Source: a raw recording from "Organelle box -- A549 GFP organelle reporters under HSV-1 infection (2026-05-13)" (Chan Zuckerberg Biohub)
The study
Live A549 human lung adenocarcinoma cells, each well carrying one GFP-tagged organelle marker, are left uninfected or infected with mCherry-tagged herpes simplex virus 1 at MOI 3, and imaged every 3 h on a spinning-disk confocal. The collection pairs organelle reporters with label-free phase, viral signal and nuclei.

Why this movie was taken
It is one of 9 uninfected control fields (well A2) for the GOLGA2 marker; 16 infected fields come from well B2. Four panels show one field: top left, GFP-GOLGA2 (Golgi apparatus), maximum projection that may not span the whole cell depth; top right, label-free phase, one plane; bottom left, the virus's mCherry channel, one plane (no virus was added here); bottom right, Hoechst (DNA), one plane. There are 8 frames, at 0 to 21 h, timed from virus addition to the infected wells; 0.352 µm per pixel. Fluorescence is reduced in size, with fixed contrast and gamma 0.7; the brightest parts can saturate. Bleaching, drift and focus are uncorrected. Cells can move, divide or detach unseen between frames. Fields of one well may overlap and are not independent replicates. The field was not chosen for what it shows and may be uneventful.

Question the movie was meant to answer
Without virus, what do the Golgi marker, cells and nuclei look like over 21 h, as a baseline for the infected wells?

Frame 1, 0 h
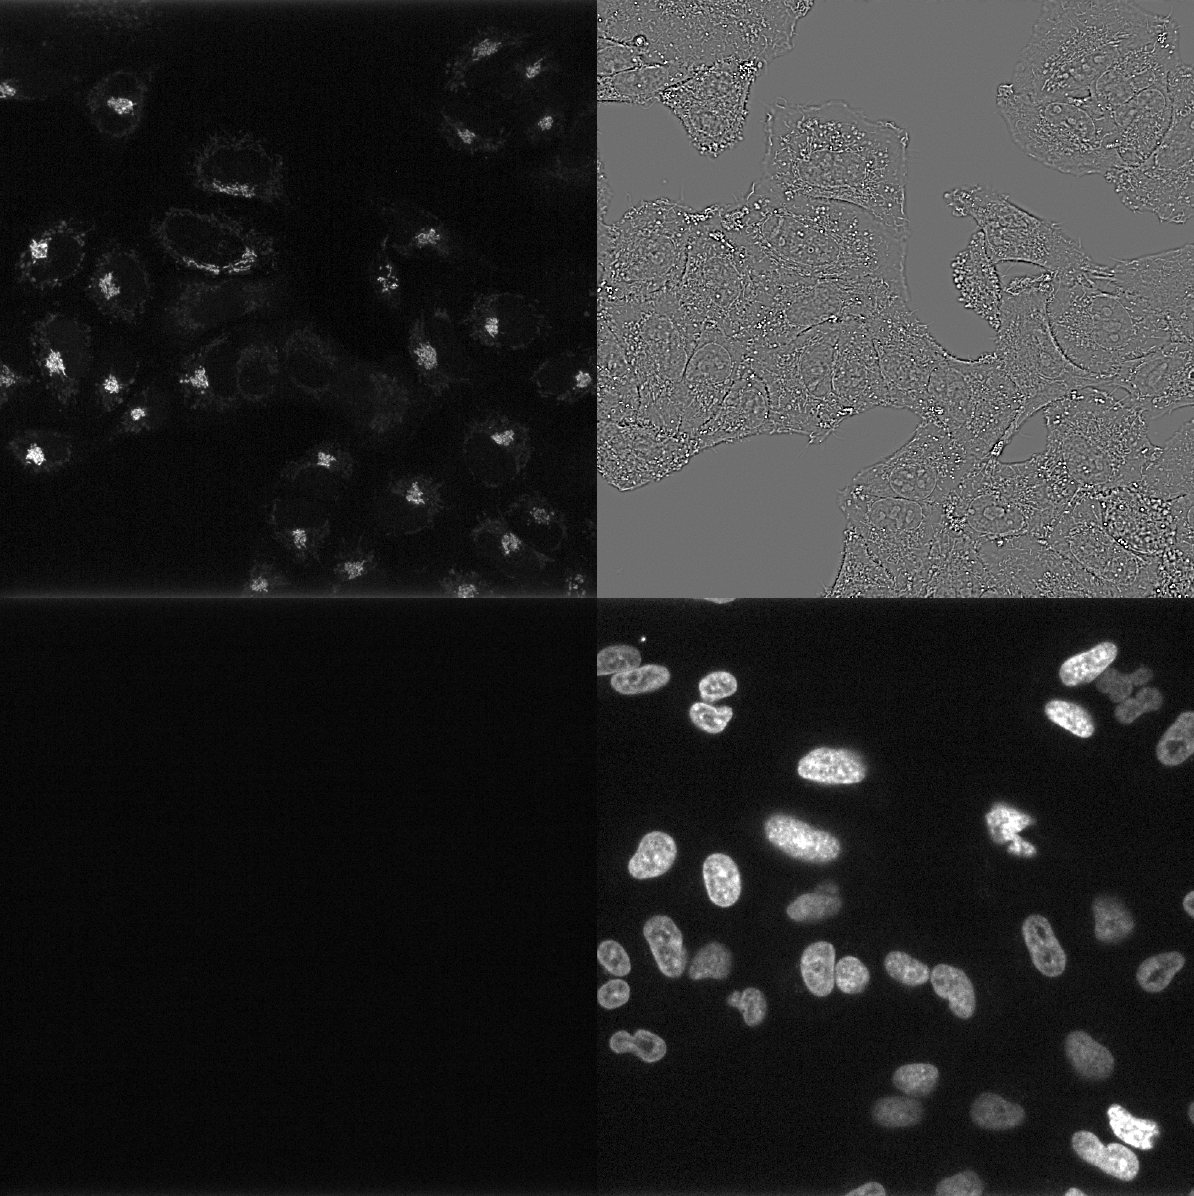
These are A549 lung carcinoma cells, an epithelial line that spreads as flat, adherent islands. GFP marks GOLGA2 (GM130), a cis-Golgi matrix protein that helps tether incoming vesicles and link stacks into a ribbon. In interphase mammalian cells, dynein gathers that ribbon along microtubules near the centrosome, and the Golgi processes and sorts secretory cargo there. HSV-1 relies on this pathway for glycoprotein maturation and envelopment, and in other work it fragments the Golgi (PMC7948757). These uninfected cells show how much Golgi shape varies without virus.

At 0 h the cells are spread and joined in subconfluent islands, with about a quarter of the field bare. Most carry one compact juxtanuclear Golgi, though two with large, bright nuclei have ribbons drawn out along one side of the nucleus. A jagged nucleus at the central gap also has its own compact Golgi; the scattered fragments beside it lie in a separate, blebbed body with no clear nucleus, perhaps a dying cell or shed fragment. Several central cells have little GOLGA2 signal, probably from uneven reporter expression. Nuclei are often notched or lobed; in the upper left, a Golgi sits between two nuclear bodies that seem to share a cell. This may reflect A549 aneuploidy, but ploidy cannot be read from a single plane. No clear mitotic figure is visible, and mCherry is dark, as expected without virus.

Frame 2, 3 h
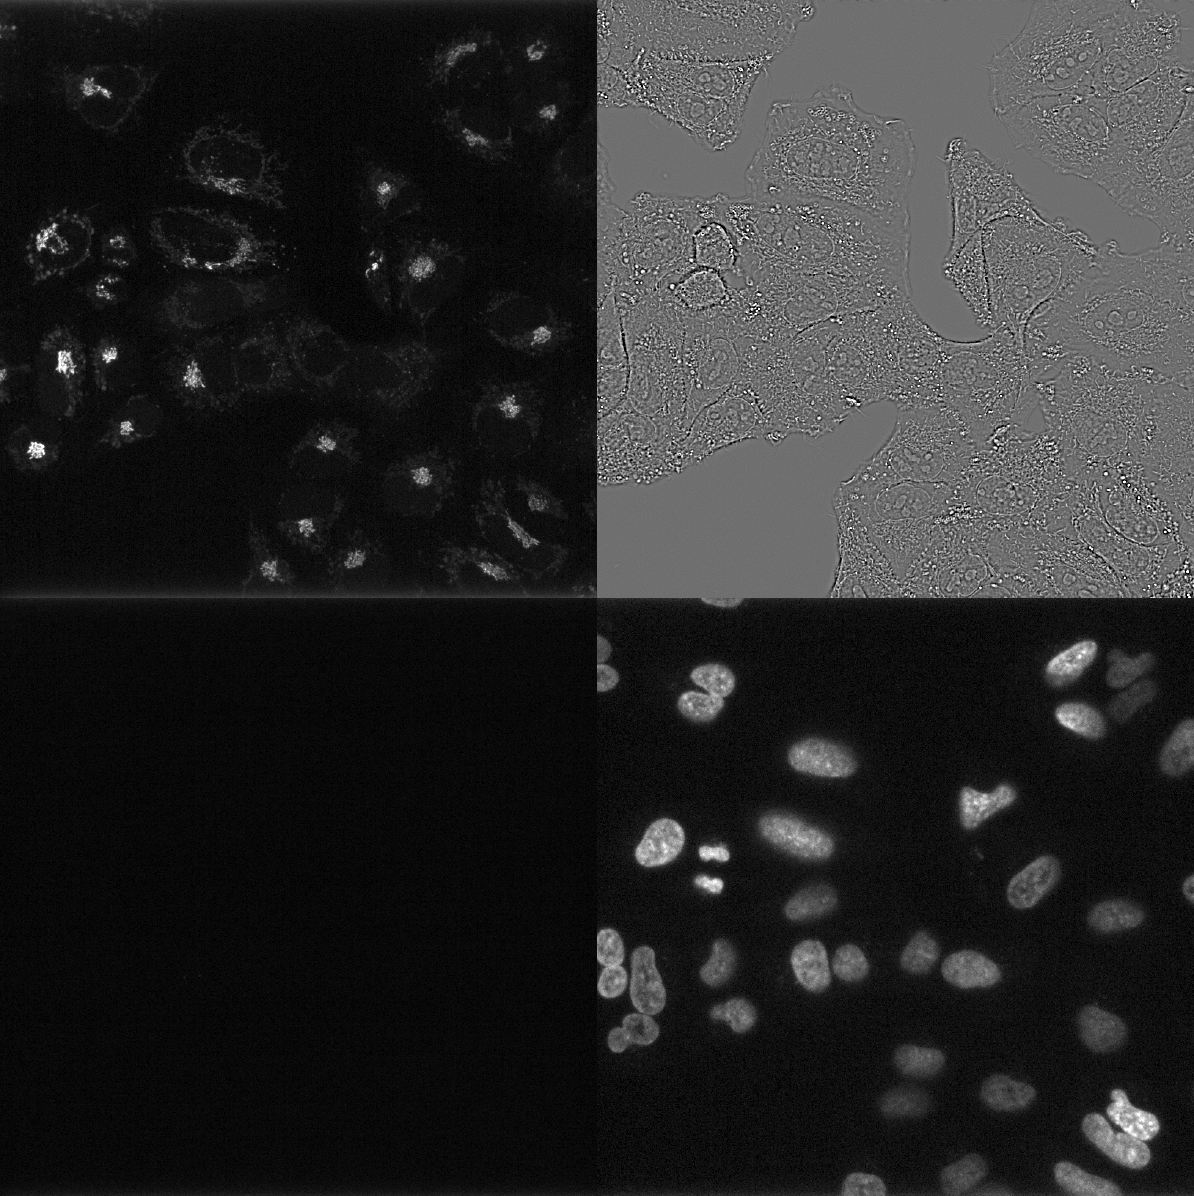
One cell in the left island has divided and is near the end of mitosis. Where an oval interphase nucleus stood at 0 h, two small, bright chromatin masses now lie parallel, inside two rounded daughters that are already separated in phase: late telophase or cytokinesis. In other work, mitotic CDK1 phosphorylates GM130, which favours importin-α binding that displaces the tether p115 and so promotes Golgi disassembly (PMC6754406); the Golgi is rebuilt as CDK1 activity falls. Here each daughter already holds several GOLGA2 clusters, probably Golgi under reassembly, so a scattered Golgi in an infected well need not mean viral damage.

The cell with the jagged nucleus is still attached, its nucleus is smoother and its own Golgi is compact, favouring deformation over death. The blebbed body below it stays separate: it keeps GOLGA2 fragments but only faint Hoechst specks and no nucleus, so it is probably a dying cell's remnant or a shed piece. In the upper left, the two nuclear bodies now meet around a cleft with the Golgi at its mouth, supporting one shared cell. Elsewhere ribbons shift or stretch as cells move. Most nuclei look dimmer, possibly from bleaching or focus.

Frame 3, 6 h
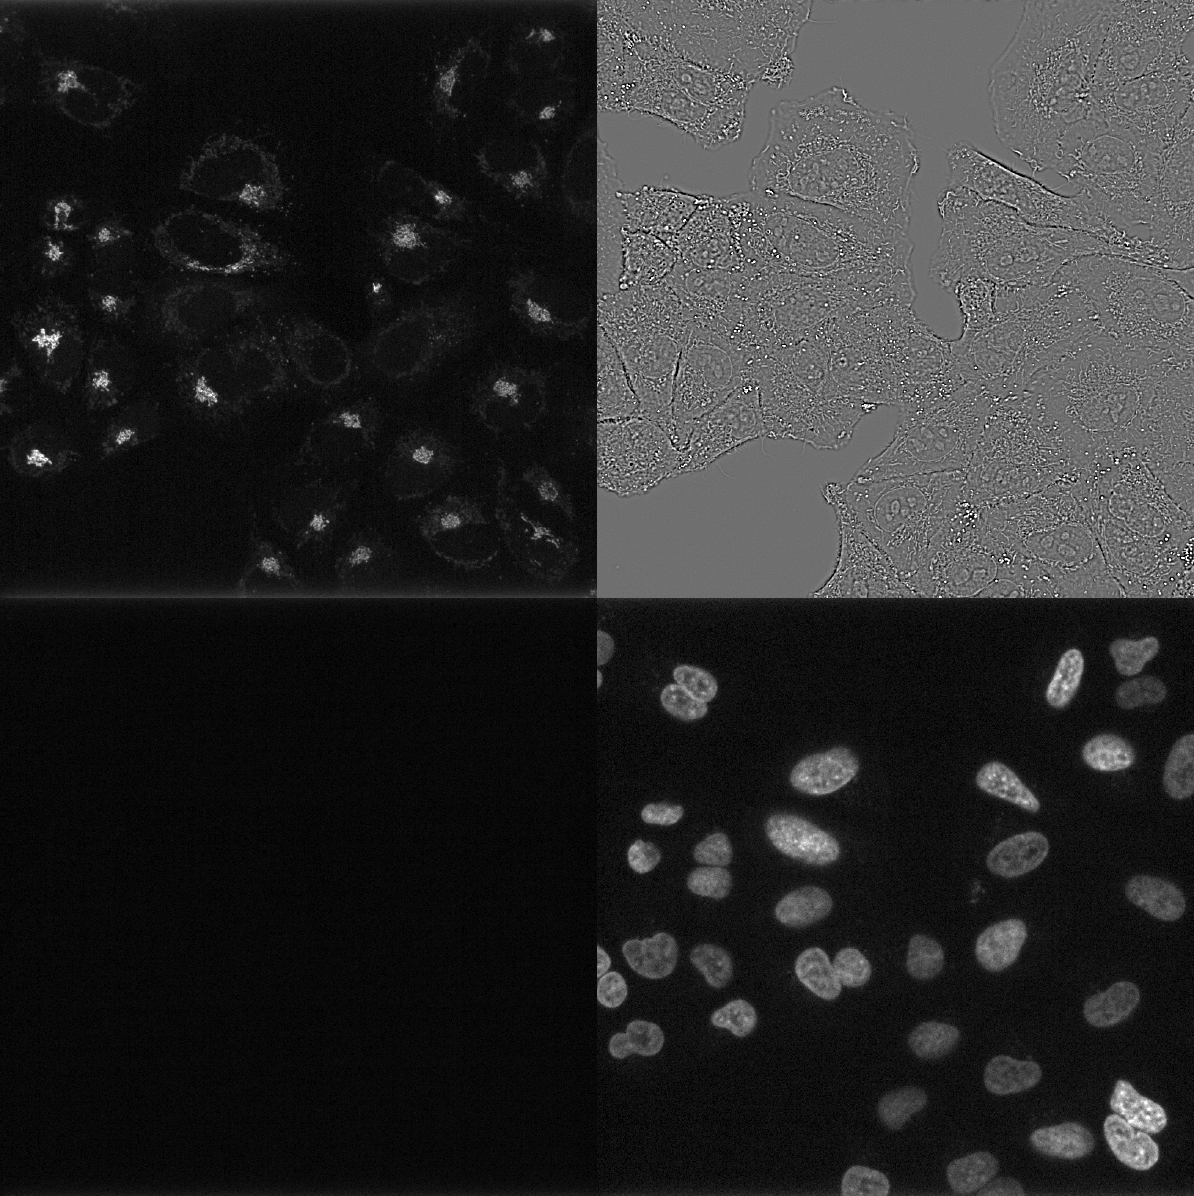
A second cell in the left island has divided. The large nucleus beside the earlier telophase pair is gone, replaced by two smaller nuclei, each with its own GOLGA2 cluster; at 3 h that cell carried one broad Golgi curving over its nucleus. Mitosis itself fell between frames. The first pair has progressed to interphase: its chromatin has decondensed into rounded nuclei, and the scattered clusters have merged into one Golgi per daughter, on the side facing away from its sister. Reassembly from telophase thus takes no more than about 3 h here, probably through microtubule-based gathering near the centrosome.

Without division, the ribbon of the large upper-central cell has also drawn into a tighter patch, its main arc shrinking from about 70° to 40° of the nuclear edge, whereas its neighbour's remains extended.

The jagged nucleus is now a smooth teardrop with a compact Golgi nearby. The blebbed body at the gap has contracted further, its GOLGA2 fragments drawn mostly into one clump beside faint Hoechst specks, which fits a dying cell's remnant or a pinched-off piece.

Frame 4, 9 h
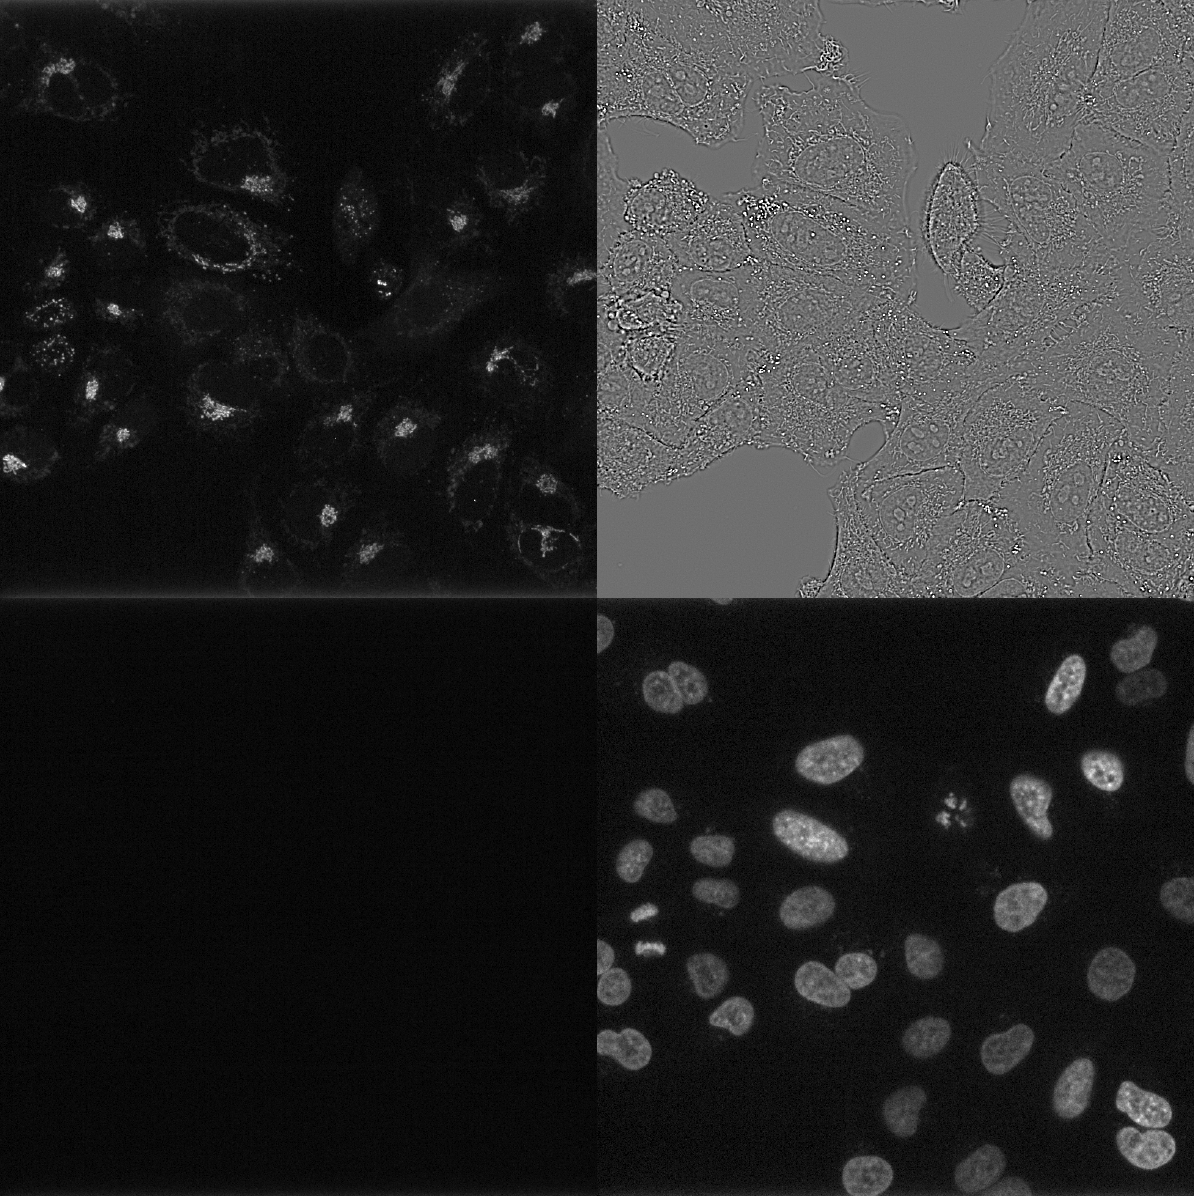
A third cell in the left island is dividing, caught in late anaphase or telophase. Its notched interphase nucleus has become two parallel, condensed bars, each in a rounded half, and its single bright Golgi is now many GOLGA2 puncta spread through both halves. It entered mitosis and separated its chromatids within 3 h, and the notched nucleus did not prevent this.

At the free edge of the central gap, another cell has contracted, leaving retraction fibres toward its neighbours; it is probably the one whose oval nucleus and compact Golgi are missing below the teardrop nucleus. Its chromatin forms a rosette of dense clumps and GOLGA2 is dispersed, with no obvious blebbing. Prometaphase, possibly abnormal, seems likelier than apoptotic fragmentation, but one plane cannot decide.

Both earlier daughter pairs keep compact Golgis. Meanwhile the ribbon of the lower large central cell wraps farther around its nucleus. A cell on the right has opened its Golgi into an arc over the nucleus, and in the lower-right pair with touching bright nuclei one cell's ribbon is thin and branched. These shapes could be interphase variation or the ribbon unlinking that other work places in G2 (PMC10941482).

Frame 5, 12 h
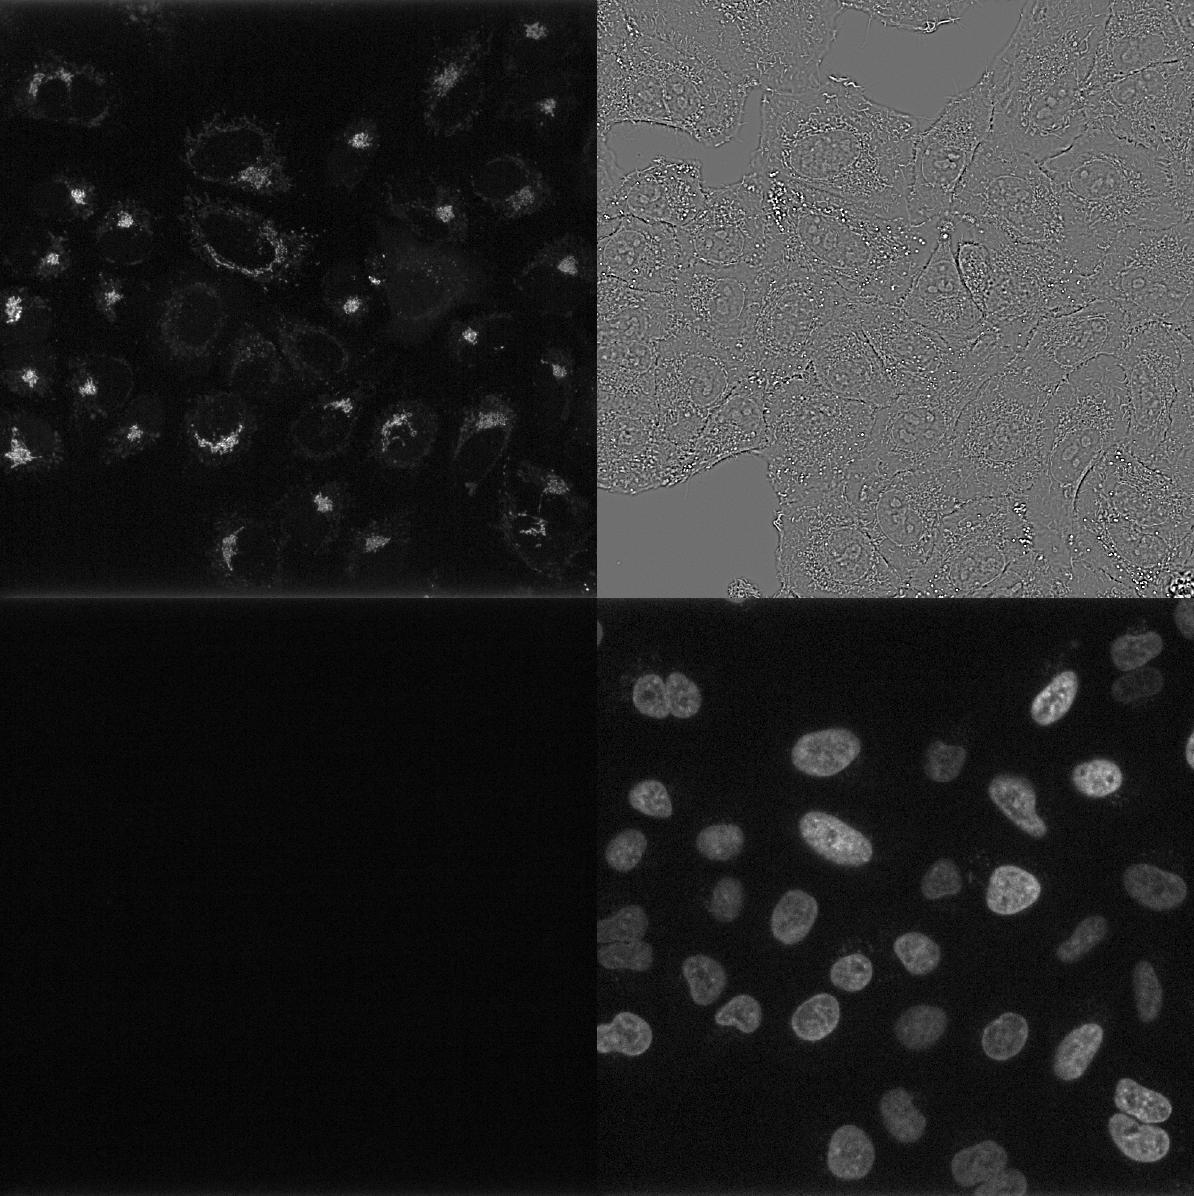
The contracted cell at the gap edge has divided: in place of its rosette lie two well-separated, decondensed nuclei, about 40 µm apart, each in a respread daughter with one compact Golgi. This supports prometaphase over apoptosis; the daughters' reattachment has helped close the central gap. The small contracted remnant persists beside the lower daughter.

The right-hand cell whose Golgi had opened into an arc has also divided, leaving two smaller, elongated nuclei, each with a compact Golgi. Its arc may have been late-G2 ribbon unlinking, although mitosis itself was missed. In the left island, the telophase bars have probably become the two flattened nuclei facing each other, their Golgis now gathered on outward sides, repeating the earlier reassembly.

Two lower cells' Golgis have opened, one into a loop and one into a crescent. The lower large central cell keeps an extended ribbon, while the upper one's stays gathered on one side. A low-GOLGA2 cell below the teardrop nucleus has filled with diffuse GFP, its nucleus about 1.5 times the typical nuclear level, with no Golgi cluster: reporter is accumulating off the Golgi. Two nuclei that touched at mid-field have separated, so they probably belonged to different cells.

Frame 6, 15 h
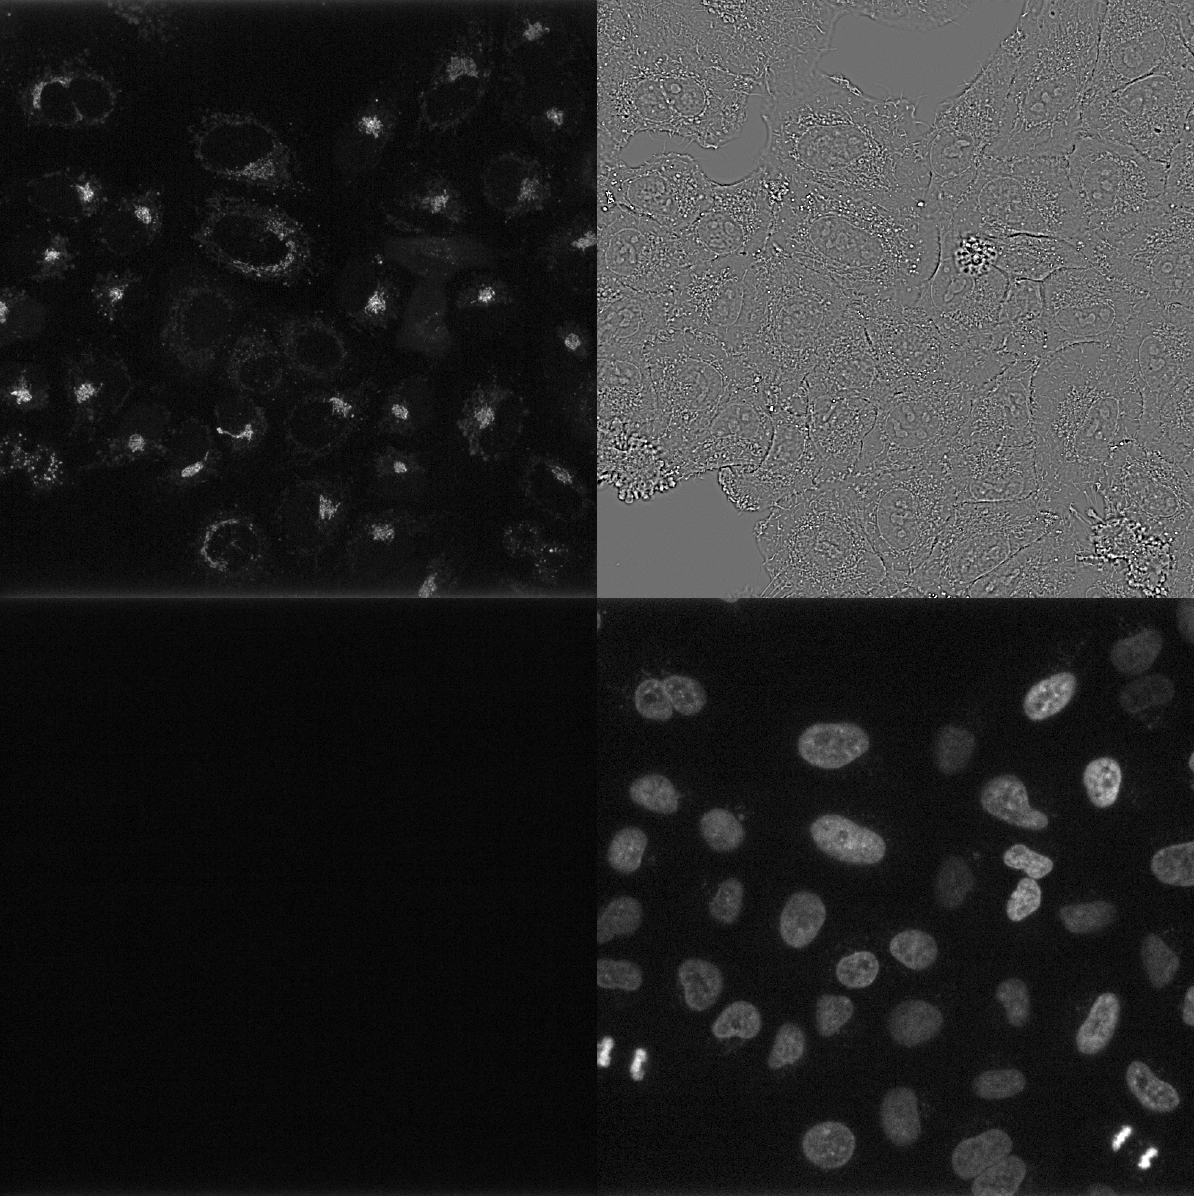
Mitosis is frequent in this interval: three cells have finished dividing and two are in late anaphase or telophase. The latter, at the lower-left free edge and lower right, hold paired condensed chromatin masses and scattered GOLGA2 puncta. Both have contracted and look blistered in phase, with retraction fibres on the lower-right cell; the paired chromatin argues for mitotic blebbing over apoptosis. The lower-right divider is the cell whose ribbon was branched at 9 and 12 h; its neighbour, whose nucleus touched it, stays in interphase, suggesting two separate cells.

The lower cell with the looping ribbon and the one with the crescent Golgi each now appear as two smaller nuclei; the loop's daughters have compact Golgis, the crescent's have bar-shaped ones. This fits G2 ribbon opening, but the lower large central cell keeps an extended ribbon undivided, so shape alone does not predict division. The central cell with diffuse GFP also divided; its daughters remain diffuse, perhaps carrying mislocalised reporter.

The contracted remnant is now a cluster of refractile vesicles, favouring a dying cell or fragment.

